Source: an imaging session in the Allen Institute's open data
# Somatostatin cells that fire for images, and a few that fire for the gaps

Somatostatin (Sst) interneurons are usually described as a brake that visual cortex applies when its input is strong. In this mouse's primary visual cortex, 31 of 45 Sst cells fitted that description and, on average, became more active when a picture appeared. Four did the reverse. They were the busiest cells on a blank screen, every picture turned them down, and they recovered in the gaps between pictures. Three of the four lay in the shallowest tissue imaged, where picture-driven cells were a minority.

The conventional majority held two further surprises. An hour of flashed pictures mostly used only a small part of the range that a film later revealed. And a cell's favourite picture depended more on where the eye was pointing than on how much time had passed.

## The circuit and the experiment

From other work, Sst cells collect excitation from nearby pyramidal neurons and return inhibition mainly to their dendrites. They also inhibit, and are inhibited by, interneurons that express vasoactive intestinal peptide (VIP). The two classes have complementary tastes: Sst cells favour high contrast, which tends to suppress VIP cells (Millman et al., 2020, eLife).

Here, Sst cells in a four-month-old male mouse carried the calcium indicator GCaMP6f, whose fluorescence is an indirect measure of firing. They were imaged about 11 times a second at three depths: 15 cells at 83 µm, 12 at 156 µm and 18 at 225 µm, although a few of the smallest may be pieces of dendrite. One of eight natural images flashed for a quarter of a second, followed by half a second of grey, over and over. The mouse earned water by licking when the image changed. On 107 occasions a flash was left out. This was the animal's third session with these images, so they were neither brand new nor long familiar. Five minutes of grey screen came before and after the hour-long task, and ten repeats of a 30-second film ended the session.

The mouse was impatient. It began a bout of licking about every three seconds and aborted 93% of its trials by licking early. It did notice changes: after a pause of a little over two seconds, it licked at 85% of changed images and 46% of unchanged ones. Because early licks postponed the next change, only 70 changes occurred, and a typical image repeated 53 times, or for about 40 seconds. The cells therefore had an unusually long time to settle on each picture.

## Two rhythms, unevenly spread in depth

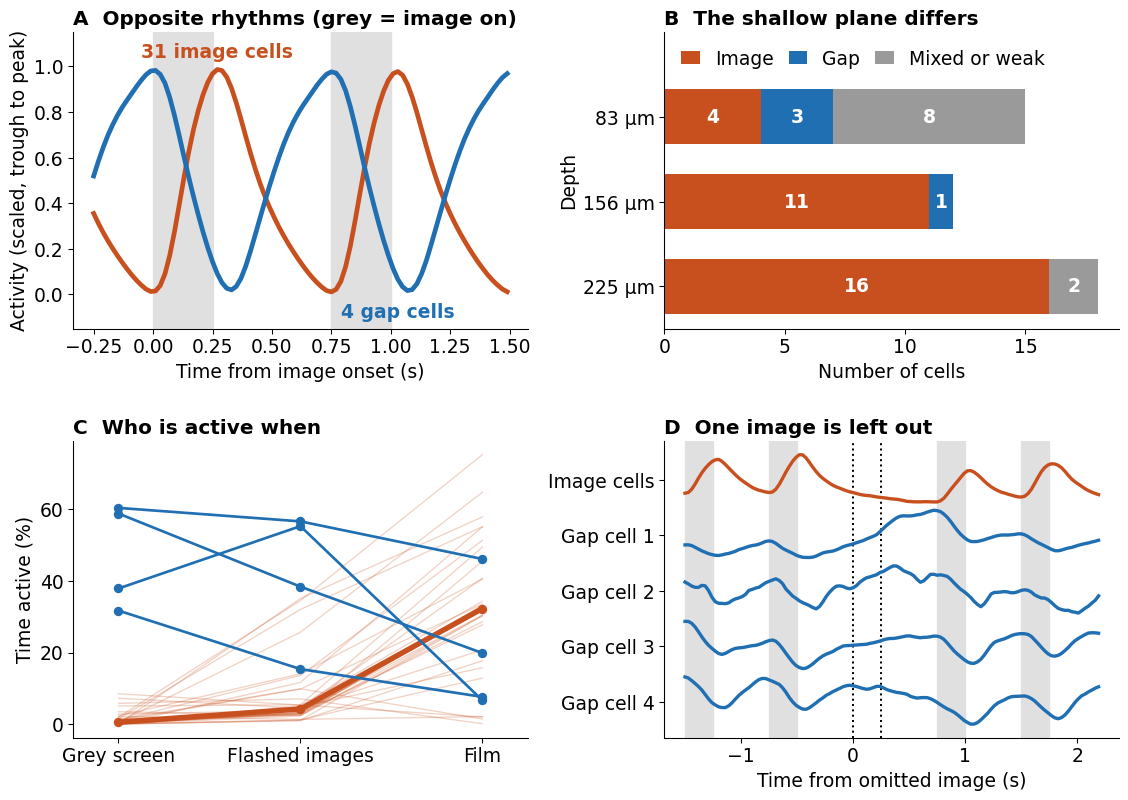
The 31 "image cells" brightened with the flashes (panel A). The typical response was small, averaging 4% and standing clear of the noise on about one flash in ten. The cells reached half their response at a median of 137 ms after image onset and peaked near 290 ms, just after the image had gone. Most reached the halfway point between 100 and 160 ms, and their order was repeatable between independent sets of flashes (rank correlation 0.82). That order may partly reflect how each cell handles calcium.

The four "gap cells" lost 30–43% of their above-resting signal with each flash. All eight images lowered all four, although one image had little effect on one cell. They were halfway down by about 160 ms, bottomed out at 310–360 ms, and climbed until the next image arrived. The rhythm persisted when the mouse was neither running nor licking, and it was present before any correction for the glow of surrounding tissue. Every cell in both groups kept its sign in both halves of the task.

The blank screen gave an independent test (panel C). There the gap cells were the four most often active of all 45, standing clearly above their resting level 32–60% of the time. The median image cell did so 0.5% of the time. Sst activity in this patch of cortex therefore did not vanish when the screen went blank. A different, much smaller set of cells carried most of it.

The depths differed (panel B). Image cells made up 27 of the 30 cells in the two deeper planes but only 4 of 15 at 83 µm, an imbalance very unlikely by chance. The gap cells leaned the other way, but three out of four could be chance. The shallow plane also held eight of the ten cells that fitted neither group. Some of these barely responded, while three were excited by one or two images and lowered by others. Two cells at 225 µm showed faint gap-like dips that depended on the correction for surrounding tissue, and they are not counted as gap cells.

One guess is that gap cells are a distinct Sst subtype in which images recruit more inhibition than excitation. But a survey of interneurons identified by gene expression found that visual responses differed between broad classes, not detectably between subtypes, and the consistently suppressed class was not Sst (Bugeon et al., 2022, Nature). Here each depth was sampled by one field, and the cells' identity rests on a genetic label that also marks a few percent of other interneurons (Hu et al., 2013, Frontiers in Neural Circuits).

## A missing image mostly just removes the dip

A cell that climbs until the next picture might be anticipating it. VIP cells climb in this way between familiar images, and climb further when an image is omitted (Garrett et al., 2020, eLife). The gap cells look strikingly like them, although they are labelled as the opposing class.

Omissions separated the four (panel D above). None showed its usual dip at the scheduled time, so the dip needs a real image and is not produced by an internal clock. One cell, at 156 µm, kept climbing to 2.5 times the level it had reached in the preceding ordinary gap. It still doubled on omissions with no licking. It was the only one of the 45 cells that an omission reliably raised. Two other gap cells roughly levelled off, and the fourth sagged. Alone among the four, it was busier in the task than on the blank screen, so it may partly be rebounding from each image. The image cells simply faded towards rest.

Even the one climbing cell need not be signalling surprise. It was about twice as active during the long blank periods as during the task, and an omission took it to roughly that blank-screen level. The simplest explanation is that each image suppresses it and a longer gap lets it recover fully.

## A film reveals how little the task asks of the image cells

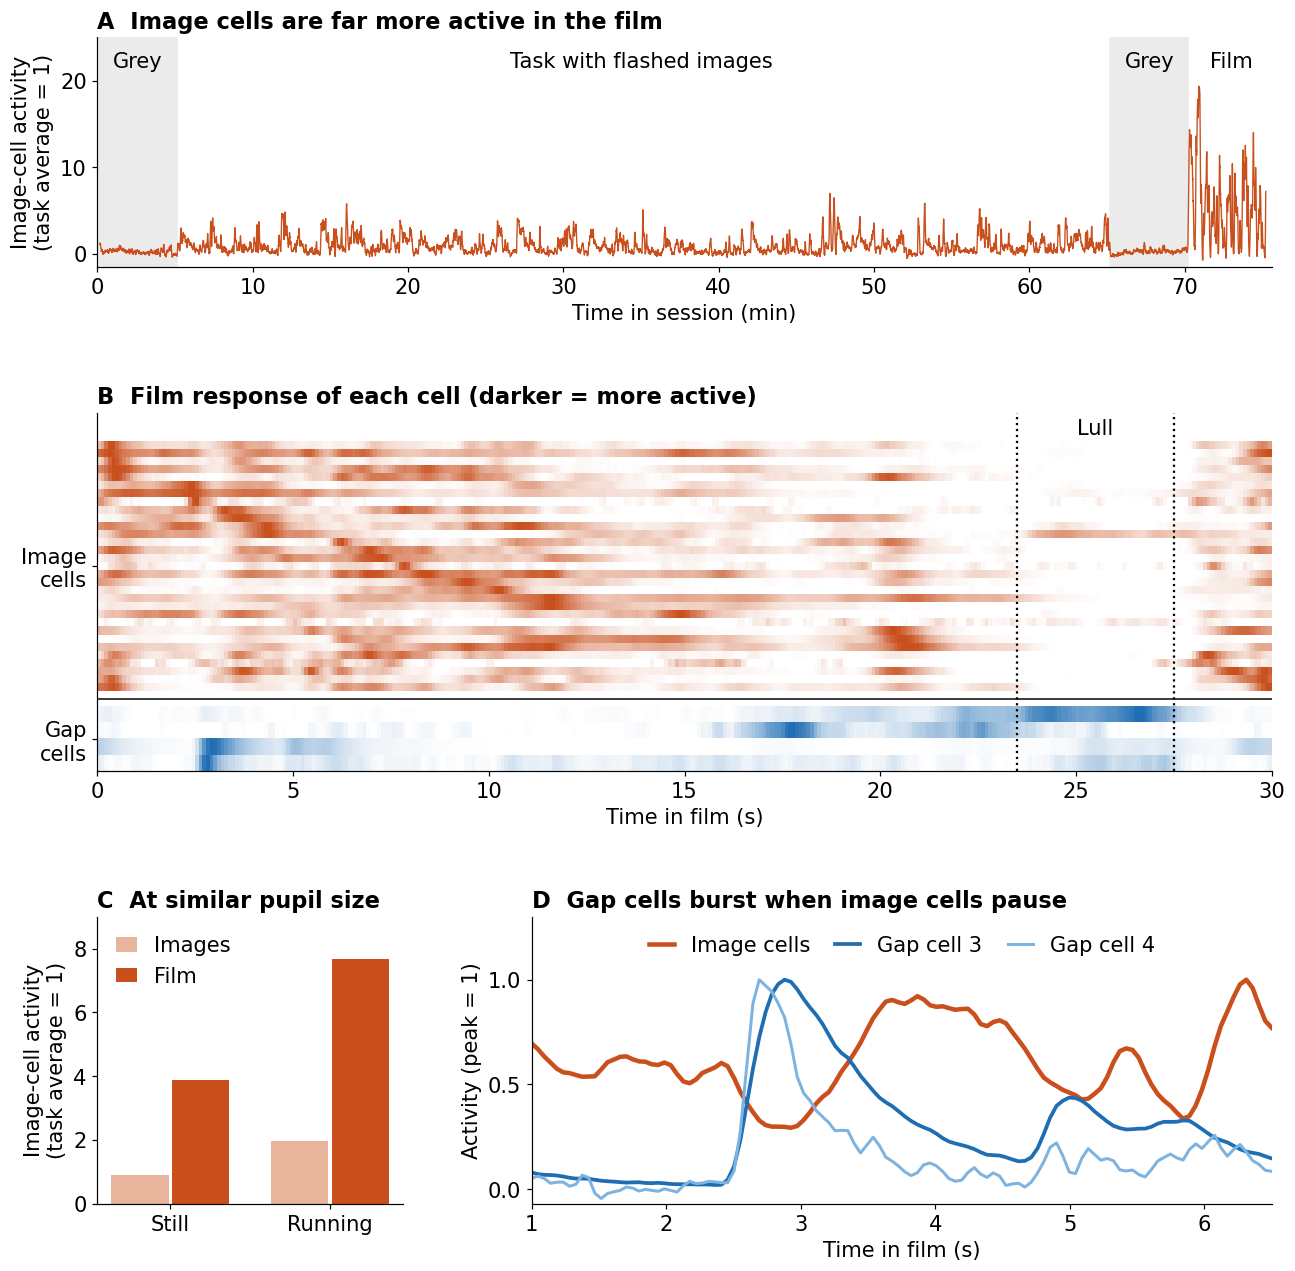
During the film, the image cells' average activity rose to 5.6 times its task level (panel A), and 28 of the 31 cells increased. The median cell was active 4% of the time during the task and 32% during the film. Each followed its own time course, which repeated well between alternate showings (median correlation 0.86; panel B).

The mouse also ran more during the film and had a wider pupil, but this explains only part of the difference. At similar pupil sizes, the film was 4.4 times as effective as the flashes when the mouse was still, and 3.8 times when it ran (panel C). Much of that remainder could reflect exposure, since the images filled only a third of the time. Freshness may add to it, as the first two showings drew twice the activity of later ones. The peaks differed too. A cell's best moment in the film, measured on separate showings, gave a median of six times the signal from its best image, or four times once running was matched.

The film also contained a four-second stretch in which the image cells, with one clear exception, fell almost silent together, to 3% of their activity in the rest of the film. The lull came on all ten showings, with no drop in average running speed. The gap cell that climbed during omissions did the opposite and became nine times more active. Two other gap cells fired a sharp burst just under three seconds into the film, one on all ten showings and the other on six. The burst coincided with a half-second pause in which the image cells' signal halved (panel D). These three gap cells did roughly three-quarters or more of their estimated firing in the third of the film when the image cells were quietest. The opposition between the groups therefore extends beyond flashed pictures.

Excitatory synapses onto Sst cells are known to strengthen during sustained firing. Continuous moving scenes may exploit this in a way that quarter-second flashes cannot, although the indicator also exaggerates sustained bursts. The lull and the pause may be dark or low-contrast moments, a guess that could not be checked against the film itself.

## Image preferences last the hour but move with the eye

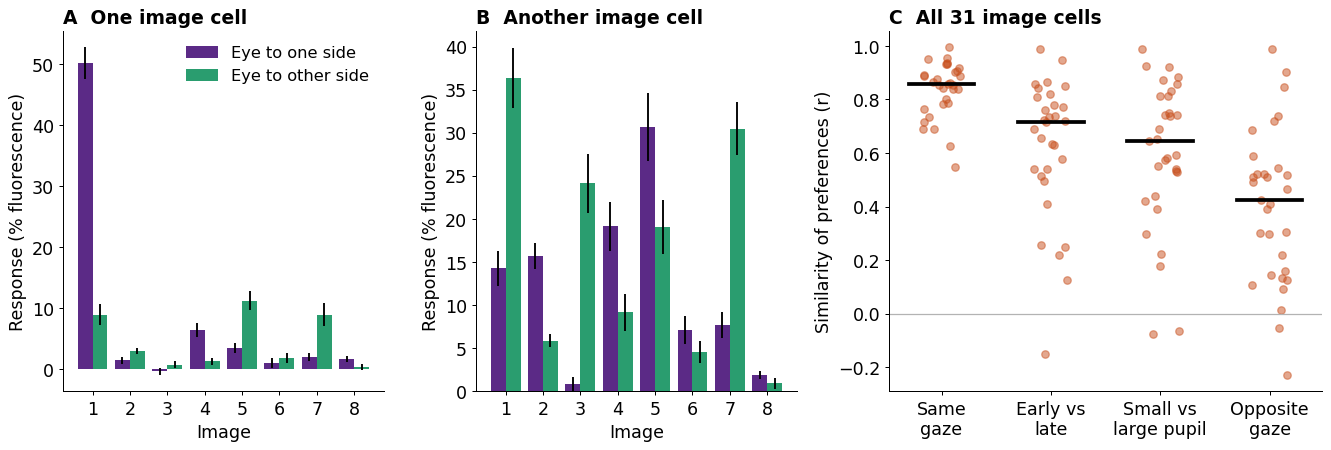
The image cells were broadly responsive but far from indiscriminate. The median cell answered seven of the eight images, and its best image gave 2.9 times the average response to the rest. Different cells had different favourites, and each image was the favourite of at least one. From a single flash, the 31 cells identified the image 61% of the time, against 12.5% by chance. The four gap cells managed 16%.

These preferences were durable. Each cell's profile across the eight images correlated at a median of 0.87 between the first and second half-hours, and 20 of 31 cells kept the same favourite, although responses shrank by about a fifth.

Eye position disturbed them far more. The mouse's gaze wandered horizontally, and the outer thirds of its range differed by a displacement of about 15% of the pupil's width. In one of the clearest cases, with the mouse standing still, a cell brightened by 50% to its favourite image when the eye was to one side and by 9% when it was to the other (panel A). Another reshuffled much of its ranking (panel B).

In smaller, comparably sized samples of flashes, preference profiles correlated at 0.86 when gaze was the same and at 0.43 when it was opposite (panel C). All 31 cells shifted in this direction. A cell kept its favourite 66% of the time at the same gaze and 31% of the time at the opposite gaze. By comparison, profiles from the first and last thirds of the task correlated at 0.71, and those from small and large pupils at 0.64. The gaze effect remained when the mouse was not running (0.80 against 0.47). In 28 cells it could be detected within unbroken runs of a single image, which argues against slow drift. Movement of the tissue under the microscope would not easily raise a cell's response to one image while lowering its response to another.

The likely mechanism is ordinary: an eye movement slides a different part of the picture over the cell's receptive field. The implication is less ordinary for cells often treated as reporting the average activity of their surroundings. Their pooling evidently preserves enough spatial detail for modest eye movements to change which Sst cells a given scene recruits.

## A change raises responses for several seconds

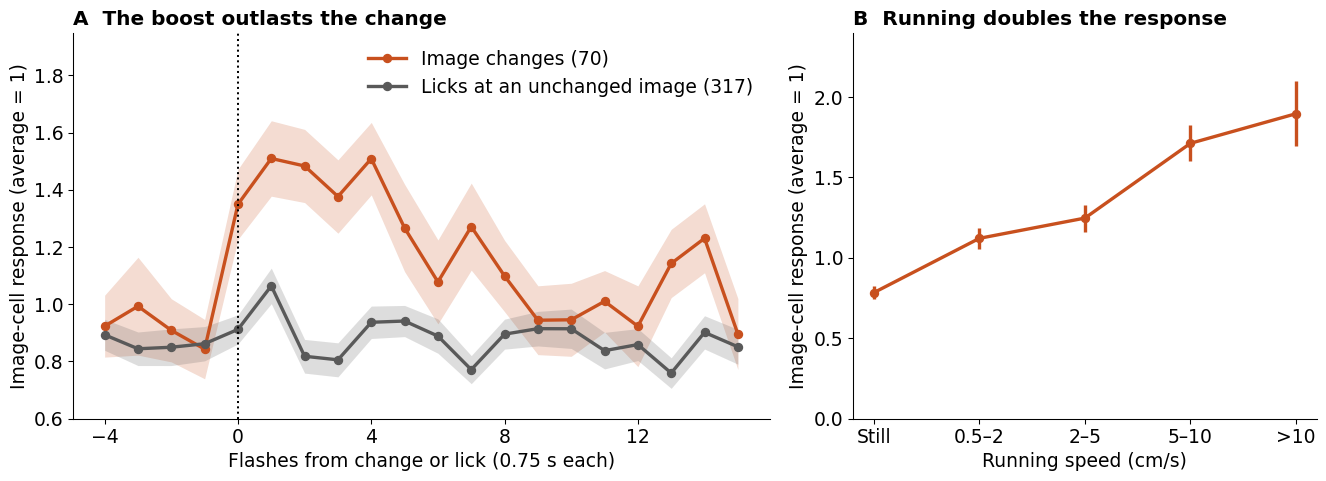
With the image cells' average flash response set to 1, the last flashes before a change evoked 0.91 and the changed image evoked 1.35 (panel A). The first repeats brought no decline. The next three flashes averaged 1.47, and 27 of 31 cells were above their earlier level. The response returned to about 1 after roughly nine flashes, or seven seconds. It then changed little, and was still 0.86 after more than 110 repeats. The cells never stopped answering a picture, however long it had been repeating.

Brief licking did not produce this boost. Around 317 licks at unchanged images, made after a similar pause, the response moved only from 0.86 to 0.90 over the same three flashes, with a small bump on the first. Nor did running start it, because the mouse slowed for three seconds after a change before speeding up again. The boost survived allowance for running, pupil size, gaze and time in the session.

One probable cause is slow adaptation in the pyramidal neurons that feed these cells, with each new image recruiting a rested set. Skipping one flash was not enough to restore the response, which was if anything smaller afterwards (0.91 against 1.08, not a reliable difference). Reward and drinking are serious rivals for the later part of the boost. The first enlarged response was under way before the typical lick, but 62 of the 70 changes were followed by water and about 15 licks, against two licks at an unchanged image. Allowing for the number of licks roughly halved the boost on the next three flashes. The eight unrewarded changes showed little boost and were too variable to settle the matter.

## Running raises both groups

Running above 5 cm/s multiplied the image cells' response by 2.4 (panel B above), and 29 of 31 cells increased. The factor was still 2.1 with the eye near its central position. Pupil size on its own did less. In the stationary mouse, the rise with each flash was only about 15% larger with a wide pupil than with a narrow one.

The gap cells, opposite in their response to images, moved the same way with behaviour. With running, average activity doubled or tripled in three of them and rose further in the fourth. It also rose 1.5- to fivefold as the pupil widened in the stationary mouse. The image cells' average activity, as distinct from their rise with each flash, gained 1.5- to twofold, so the groups differed only in degree.

This does not fit the simple scheme in which running activates VIP cells and thereby silences Sst cells. It agrees with reports that running increases Sst activity when there is something to see (Pakan et al., 2016, eLife; Dipoppa et al., 2018, Neuron). A plausible account is that running amplifies the visual excitation reaching image cells, while arousal lifts both groups. In that picture, the stimulus selects which Sst cells are active and the animal's state sets how strongly.

## From flash to flash, the two groups are not a tight seesaw

Image cells fluctuated together only modestly. With the image accounted for, their flash-to-flash responses correlated at an average of 0.11. Accounting also for running, pupil, licking, gaze and tissue movement left 0.08, with 89% of pairs positive and shuffled data giving zero. One fluctuation common to the group carried about 14% of the remaining variance, and no strong subgroups stood out.

Cells with similar image preferences shared about twice as much as cells with dissimilar ones (0.12 against 0.06). Horizontal distance made no detectable difference, and pairs in different planes still correlated at 0.07. This suggests that shared input follows what the cells respond to more than where they sit, though imperfectly measured eye movements could contribute. Three of the gap cells formed a loose group of their own, with correlations of 0.16–0.35 that extended across two planes. The fourth was largely independent of them.

If the image cells were what silenced the gap cells, an unusually large image response should leave the gap cells unusually quiet. It did not. With stimulus and behaviour accounted for, the two groups correlated at between −0.04 and +0.15, depending on how activity was measured. Their alternation therefore looks like two opposite responses to the same visual input, although so small a sample could miss inhibition between them. Unrecorded interneurons, or a loss of excitation when the image appears, could equally produce the dips.

## What this one mouse suggests

In this session, Sst activity had at least two sources. A large, mostly deeper group carried a detailed, gaze-dependent account of the scene, which grew with running, after a change and above all with continuous film. A small group was active without any picture, was interrupted by each one, and in the film fired mostly when the first group paused. An average over all Sst cells would partly cancel the two.

Sst responses are known to grow as a stimulus becomes familiar over days (Hayden et al., 2021, Journal of Neuroscience), so the modest task responses may partly reflect these images being only three sessions old. One session cannot test that, and four cells cannot establish a cell type. They do make a testable prediction: if gap cells are true Sst cells, some dendrites should receive more Sst inhibition between pictures than during them.

